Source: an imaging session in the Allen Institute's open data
# After 2,134 showings of one grating, the cells that prefer it answer twice as strongly

Neurons usually answer less to something they keep seeing. While one grating was flashed at this mouse for 27 minutes, the cells that preferred it weakened only modestly and then recovered. When the repetition stopped and the grating came back as one among many, they answered twice as strongly as they had before. Cells that preferred the perpendicular grating had changed little.

The same recording shows that much of what looks like surprise in this cortex has simpler causes, and that deep cells in two different areas can have more in common with each other than with the cells just above them.

## The circuit and the experiment

Primary visual cortex (V1) is the main cortical target of the visual thalamus. The lateromedial area (LM) borders it, receives its output and projects back to it. Here both were imaged together in a 15-week-old male mouse, each at four depths of about 65, 190, 295 and 400 µm. The calcium indicator, jGCaMP8s, was expressed in excitatory and inhibitory neurons alike and tethered to ribosomes to concentrate it in cell bodies. The sample holds 1,033 V1 cells and 1,026 LM cells, each measured 9.5 times a second for 73 minutes. Responses below are percentage changes in fluorescence.

The mouse had no task and moved on its wheel only 9% of the time. Full-screen drifting gratings appeared for 0.37 s every 0.7 s, with grey between. A six-minute mixed block presented 14 directions, a stationary grating and a blank in random order. In the repetition block that followed, one grating, the standard, made up 94% of trials. Four rare events interrupted it 35 times each: a 45° turn, a 90° turn, a stationary grating and an omission. The mixed block was then replayed in exactly the same order. Later came a fast grating sequence, gratings at irregular intervals, a grating of changing speed, a noise movie and small patches.

The basic properties were ordinary. Tuned responses began 50–75 ms after a grating appeared. Grating direction explained more than a tenth of the response variance in 25% of V1 cells and 38% of LM cells, called well tuned below. Patches revealed position-dependent responses in 56% of cells, and the two areas looked at regions about 14° apart. The movie drove repeatable activity in 86%.

## 1. Responses to the repeated orientation double

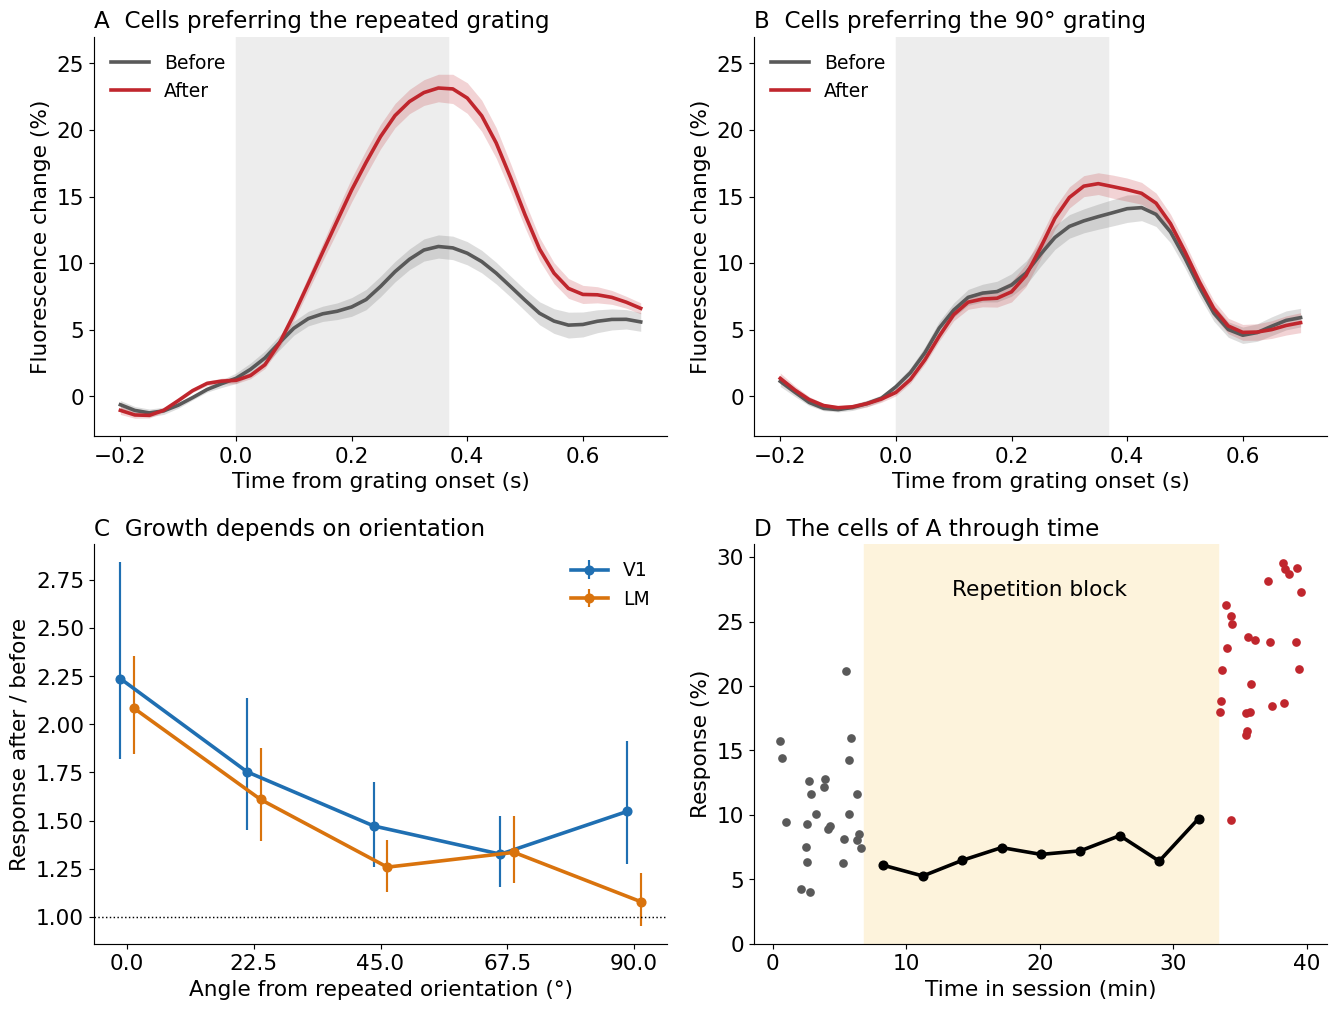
*A and B: responses in the mixed blocks before and after repetition; grey marks the grating, and bands are standard errors. C: growth of cells' responses to their preferred grating, with 95% intervals. D: single trials in the mixed blocks, and three-minute averages between them, which are lowered by fluorescence left over from the preceding repeat.*

Well-tuned cells that preferred the standard's orientation raised their response from 8.8% to 18.8%, a factor of 2.1 (95% interval 1.9–2.5). The factor fell to 1.6 for cells preferring gratings 22.5° away, about 1.3 at 45° and 67.5°, and 1.1 at right angles. Each cell's preference was judged on trials other than those used to measure its growth.

The change followed the orientation of the stripes, whichever way they moved. Cells preferring the reverse direction, which never appeared in the repetition block, also grew by 2.1. Of 145 cells preferring either direction along the repeated axis, 57% grew significantly and 5% shrank. Of 100 cells preferring the perpendicular axis, 23% grew and 12% shrank. Among the most strongly tuned cells in each block, the share preferring the repeated axis rose from 16% to 32%.

Measured behaviour does not account for this. The numbers come from trials on which the mouse stood still, and with pupil size and horizontal eye position matched between blocks the two factors remained 2.2 and 1.1. The pattern was present in raw fluorescence and in inferred spiking events. Cells chosen only for their responses in the first block, a choice that works against growth, still grew by about 1.7 for the repeated orientation and 1.0 for the perpendicular one. The focal planes drifted by 8–10 µm, but drift has no evident reason to favour an orientation.

Both areas showed the effect, with factors of 2.1 and 1.1 in LM and 2.2 and 1.5 in V1; neither was reliably more selective. Responses to the perpendicular orientation grew by half or more in V1 at 198 µm and in LM at 296 µm, so some general rise in responsiveness accompanies the selective one. The spread was also uneven: of three directions lying 22.5° from the repeated axis, one doubled and two grew by about 1.4.

Other work offers partial precedents. Gratings repeated over days enlarge evoked potentials in mouse V1, but that change takes hours to emerge, and the cell bodies of layer 4 neurons respond less (Kim and colleagues, 2020). In anaesthetised mice, twelve minutes of one grating pulled some cells' tuning towards it (Jeyabalaratnam and colleagues, 2013). The present change, in an awake animal and within half an hour, looks closer to the second. Because only one orientation was repeated, the session cannot prove that repetition caused it. This orientation began with weaker responses than the perpendicular one, 8.8% against 12.6%, and the two were level in the later fast sequence, so recovery from some earlier depression remains possible.

## 2. The growth builds slowly and shows fully when the stimuli vary

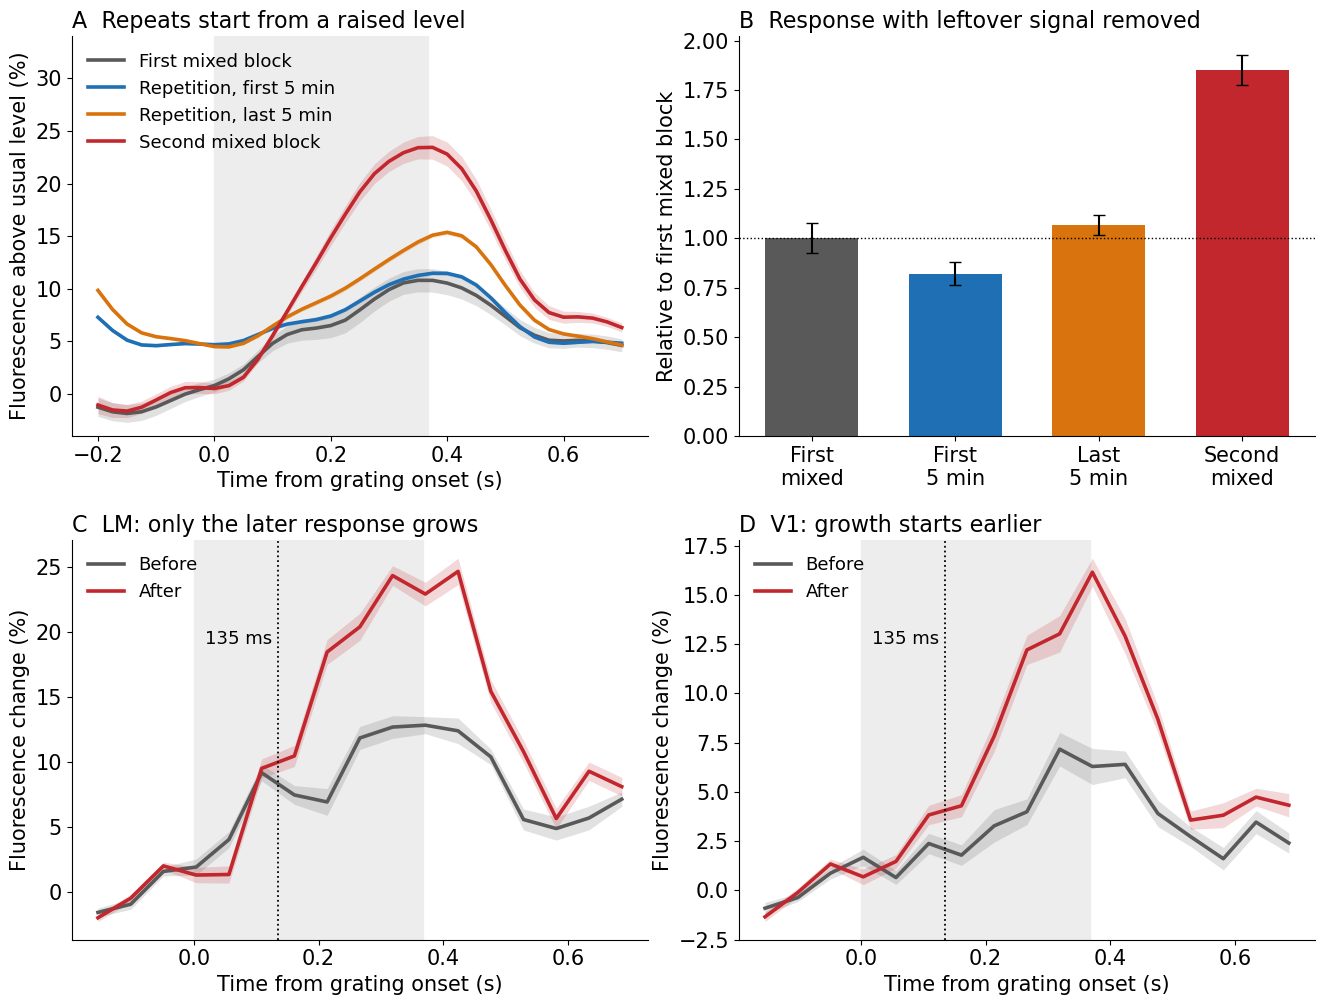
*A and B: 56 cells preferring the standard. C and D: cells preferring the repeated axis, in the mixed blocks before and after repetition. Bands and error bars are standard errors.*

During the repetition block, the 56 cells preferring the standard seemed strongly adapted. Their rise at each grating fell from 10.4% in the first mixed block to 5.6% in the first five minutes of repetition. Most of that fall reflects slowly fading calcium: each repeat began on the tail of the last, and the cells still reached the same peak. With the leftover signal removed, they had weakened by only about a fifth. By the last five minutes they were back at their original strength. In the second mixed block they jumped to nearly twice that, and the response did not fade over those six minutes.

The rare stationary grating, which had the same orientation, gave a second view of the build-up. In cells preferring that orientation, its response rose from 6.1% on the first ten presentations to 10.1% on the last ten. The correlation with time was 0.75, and 0.64 after allowing for pupil size.

In LM only the later part of the response grew. Between 30 and 135 ms after onset, the cells gave 6.0% before and 4.8% after, no reliable change. Over the next 105 ms they reached 6.8% before and 13.2% after. Originally the response sagged at this point, at about the time when average activity across the population dipped. After repetition it kept rising. In V1 the weak early response grew too, from 1.7% to 2.8%, and more clearly in inferred spiking events; the later one went from 2.2% to 5.8%.

Two processes with opposite signs would explain this: an adaptation that lifts when the stimuli vary, and a slow enhancement that outlasts it. A reasonable guess for LM is that a delayed, orientation-tuned inhibition weakens with use. Stronger recurrent excitation between similarly tuned cells would fit too, and the early growth in V1 leaves room for stronger input from the thalamus. The recording cannot separate these.

## 3. A rare orientation boosts the cells tuned to it

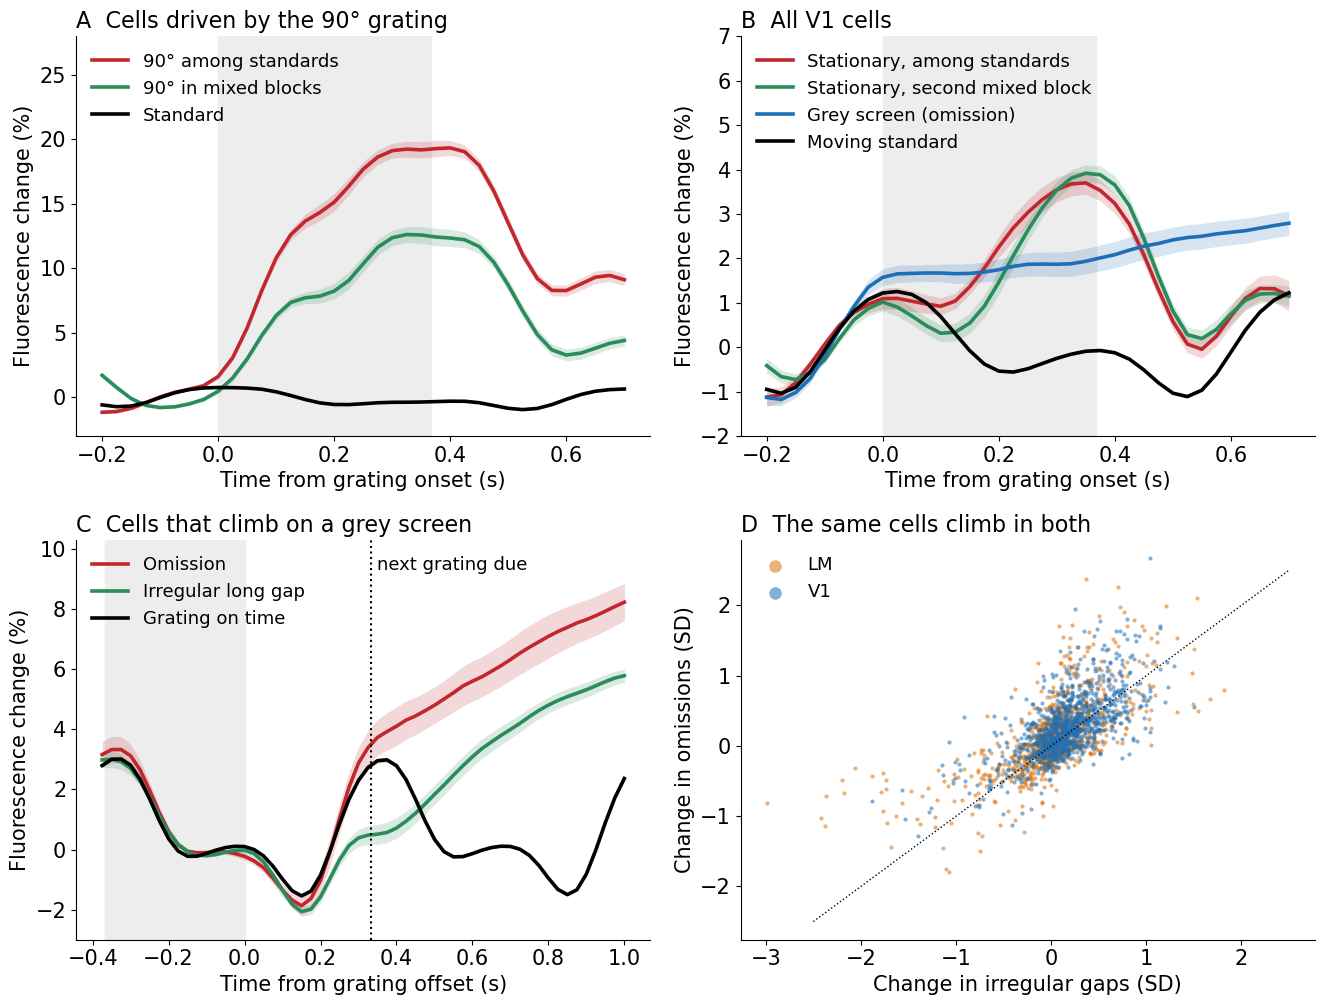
*A and B: responses to rare gratings and their controls. C: activity after a grating ends. D: each cell's change on a grey screen, in units of its own standard deviation.*

The 85 cells driven by the 90° grating answered 1.5 times as strongly when it interrupted the standards as when it appeared in the mixed blocks (interval 1.3–1.7). For the 45° grating the factor was 1.3, and it was reliable only in LM. Few cells showed the effect on their own: 2.8% of all cells answered the rare 90° grating significantly more, and 1.0% less.

Such enhancement is usually called deviance detection, and electrical recordings place it 150–230 ms after onset in the upper layers (Gallimore and colleagues, 2023 preprint). Here the advantage was already present in the first 135 ms, 9.3% against 5.4%. The cells were also better rested, since this grating was four times rarer among the standards than in the mixed blocks. Brief rest explains little: within the mixed blocks they reached the same fluorescence whether or not a similar orientation had appeared in the last 1.5 s. Recovery from a slower adaptation would fit the early onset, and a true signal of surprise may add to it.

## 4. V1 prefers a stationary grating to the moving one

The stationary grating raised the average V1 cell by 3.3%, whereas the moving standard lowered it by 0.4%. It beat the standard in 36% of V1 cells, including 53% of those at 295 µm, and in 18% of LM cells. Yet a grey screen in its place raised the average V1 cell by 2.1%, and only about 14% of cells in either area answered the stationary grating more than grey. Much of V1's preference therefore reflects suppression by the moving grating.

These cells did not need a broken expectation. In the second mixed block, where no particular grating could be expected, the stationary one again gave 3.3%, against 0.7% for the same grating in motion. In the first mixed block it had given only 1.5%, and the rise on blank trials had also been half as large. Compared with that block alone, a slow change across the session would have passed for a doubling by surprise.

The grating of changing speed points to the cause. V1 cells at 198 and 295 µm tended to be more active when it slowed, with a correlation of −0.37 between speed and their mean activity; time-shifted controls stayed within ±0.12. The cells that most favoured the stationary grating tended to be those that favoured slow drift. The two upper LM planes showed no such preference on average. The standard, at 50° per second, was probably too fast for much of this V1 population. Muzzu and Saleem (2021) likewise attributed responses to halted visual flow to ordinary stimulus preferences.

## 5. Omissions uncover cells that the gratings hold down

When a standard was left out, 29% of cells were more active than on a normal trial. The share reached 45% in the two deeper V1 planes and was only 9% in the deepest LM plane.

For many cells, grey is simply the better stimulus. Averaged over directions, full-screen gratings lowered activity relative to a blank in 29% of V1 cells and raised it in 13%. At 295 µm they excited only 9% of V1 cells, or about 30% at each cell's best direction, whereas small patches over the receptive fields excited 46%. This suggests suppression from the surround, although the patches also had finer stripes and a different drift rate.

A group of 481 cells, identified from blanks in the mixed blocks, dipped about 0.15 s after each grating ended and then climbed. Normally the next grating cut the climb short. During an omission it continued for the whole second of grey and reached 7.3%. When gratings came at irregular intervals, so that no particular moment was expected, long gaps produced a similar climb, to 5.2%. Across all cells, the change during omissions and the change during irregular gaps correlated at 0.69.

The extra two percentage points in the regular stream were already present at the moment the grating was due, before its absence could be seen. That head start could be anticipation of the rhythm. It could also be a rebound that depends on recent stimulation, since in the irregular block it was larger when the preceding gap had been short. Either way, the later climb looks like release from suppression, as Huang and colleagues (2026) concluded for ramping cells in passive mice. The pupil widened by 3.8% after omissions but by only 0.4% in irregular gaps, so the animal may register the broken rhythm. However, the equally rare turns left the pupil unchanged and the stationary grating narrowed it, so it may simply follow the pattern of light.

## 6. Arousal lifts the deep cells and quiets part of the surface

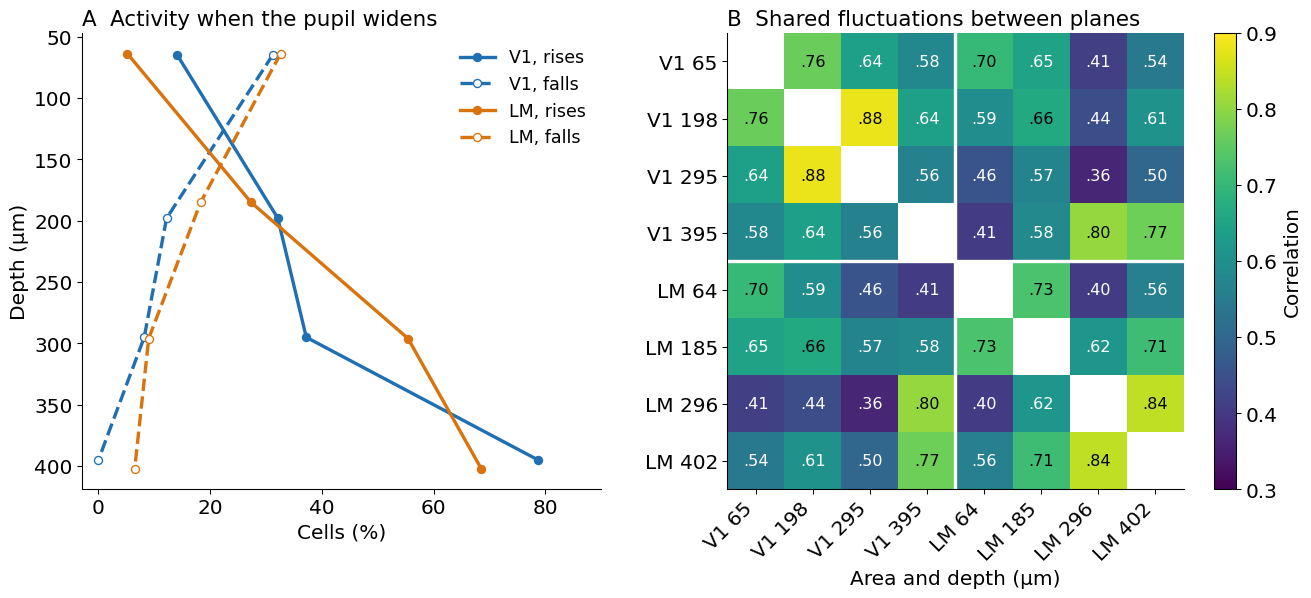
*A: cells whose activity rose or fell with pupil size beyond time-shifted controls. B: correlations between the planes' mean responses to identical standards, with the mouse still and the influence of pupil size removed.*

The mouse's brief runs came with large pupil dilations, and a cell's reaction depended on its depth. In V1, the share of cells whose activity rose with the pupil went from 14% at the top through 32% and 37% to 79% at the bottom. In LM it went from 5% through 27% and 55% to 68%. Near the surface the opposite reaction was commoner: 31% of V1 cells and 33% of LM cells grew quieter, against none and 7% in the deepest planes. Individual cells kept their relation to the pupil in later blocks, with a correlation of 0.80 across cells.

The two ends of the gradient may have different causes. With running periods excluded, 43% of the deepest V1 cells and 56% of the deepest LM cells still followed the pupil. The excess of suppressed cells at the surface disappeared, and in V1 at 295 µm more cells now fell than rose. A plausible guess is that neuromodulators excite the deepest cells whenever arousal rises, and that movement adds inhibition near the surface. The tissue around the cells showed the same gradient, so blood flow or brain movement could contribute. However, the gradient also held for brief inferred spiking events, which such slow artefacts should affect less.

## 7. Deep cells fluctuate together across the area border

Even with the mouse still, responses to identical standards varied from trial to trial, and the variation was organised by depth. The V1 population at 395 µm tracked the LM populations at 296 and 402 µm with correlations of 0.80 and 0.77. It tracked the V1 population just 100 µm above it at only 0.56, and the ordering held in nine of ten successive stretches of the block. Deep V1 and deep LM were not scanned at the same instant, so optical crosstalk is an unlikely cause. The tightest links of all still lay within an area, 0.88 in V1 and 0.84 in LM.

V1 at 395 µm and LM at 296 µm shared an anatomical feature. They held the largest cell bodies, about 17 µm across, against 13 µm in V1 at 295 µm. Both may therefore lie in layer 5, with the layers sitting at shallower recorded depths in LM. Their partnership partly reflects the animal's state. Allowing also for eye position, eyelid opening, small movements and delayed pupil changes narrowed the contrast to 0.69 against 0.59, and left single pairs of cells about equally correlated either way. The advantage came mostly from fluctuations slower than several seconds, and in the grey gaps of the irregular block deep V1 was closer to its own upper neighbour, 0.77 against 0.65. A slow, arousal-related input common to the deep layers, perhaps from a neuromodulatory system or higher-order thalamus, is the likeliest guess.

Within a plane, distance mattered modestly. V1 pairs 15–30 µm apart correlated at 0.083 and pairs 300–400 µm apart at 0.057. Neighbours were hardly more alike in tuning than distant cells. Yet tuning left a mark between stimuli. During 90 grey gaps of about a second, similarly tuned cells in different planes of the same area correlated at 0.035, and oppositely tuned cells at 0.018. No shuffle of the tuning gave so strong a relation. Cells that answer to the same grating thus form loose, spatially scattered groups, probably through shared input or mutual connections.

## What this session adds

These are measurements from one mouse on one day, with excitatory and inhibitory cells pooled, layers inferred and earlier exposure to the gratings unknown. Within those limits, the cortex that left the repetition block differed from the one that entered it. Cells preferring the standard answered it at close to their original strength while it was frequent, and emerged with a doubled response to its orientation. Repeating a different orientation in another session would show whether the growth follows the stimulus, as this account predicts.

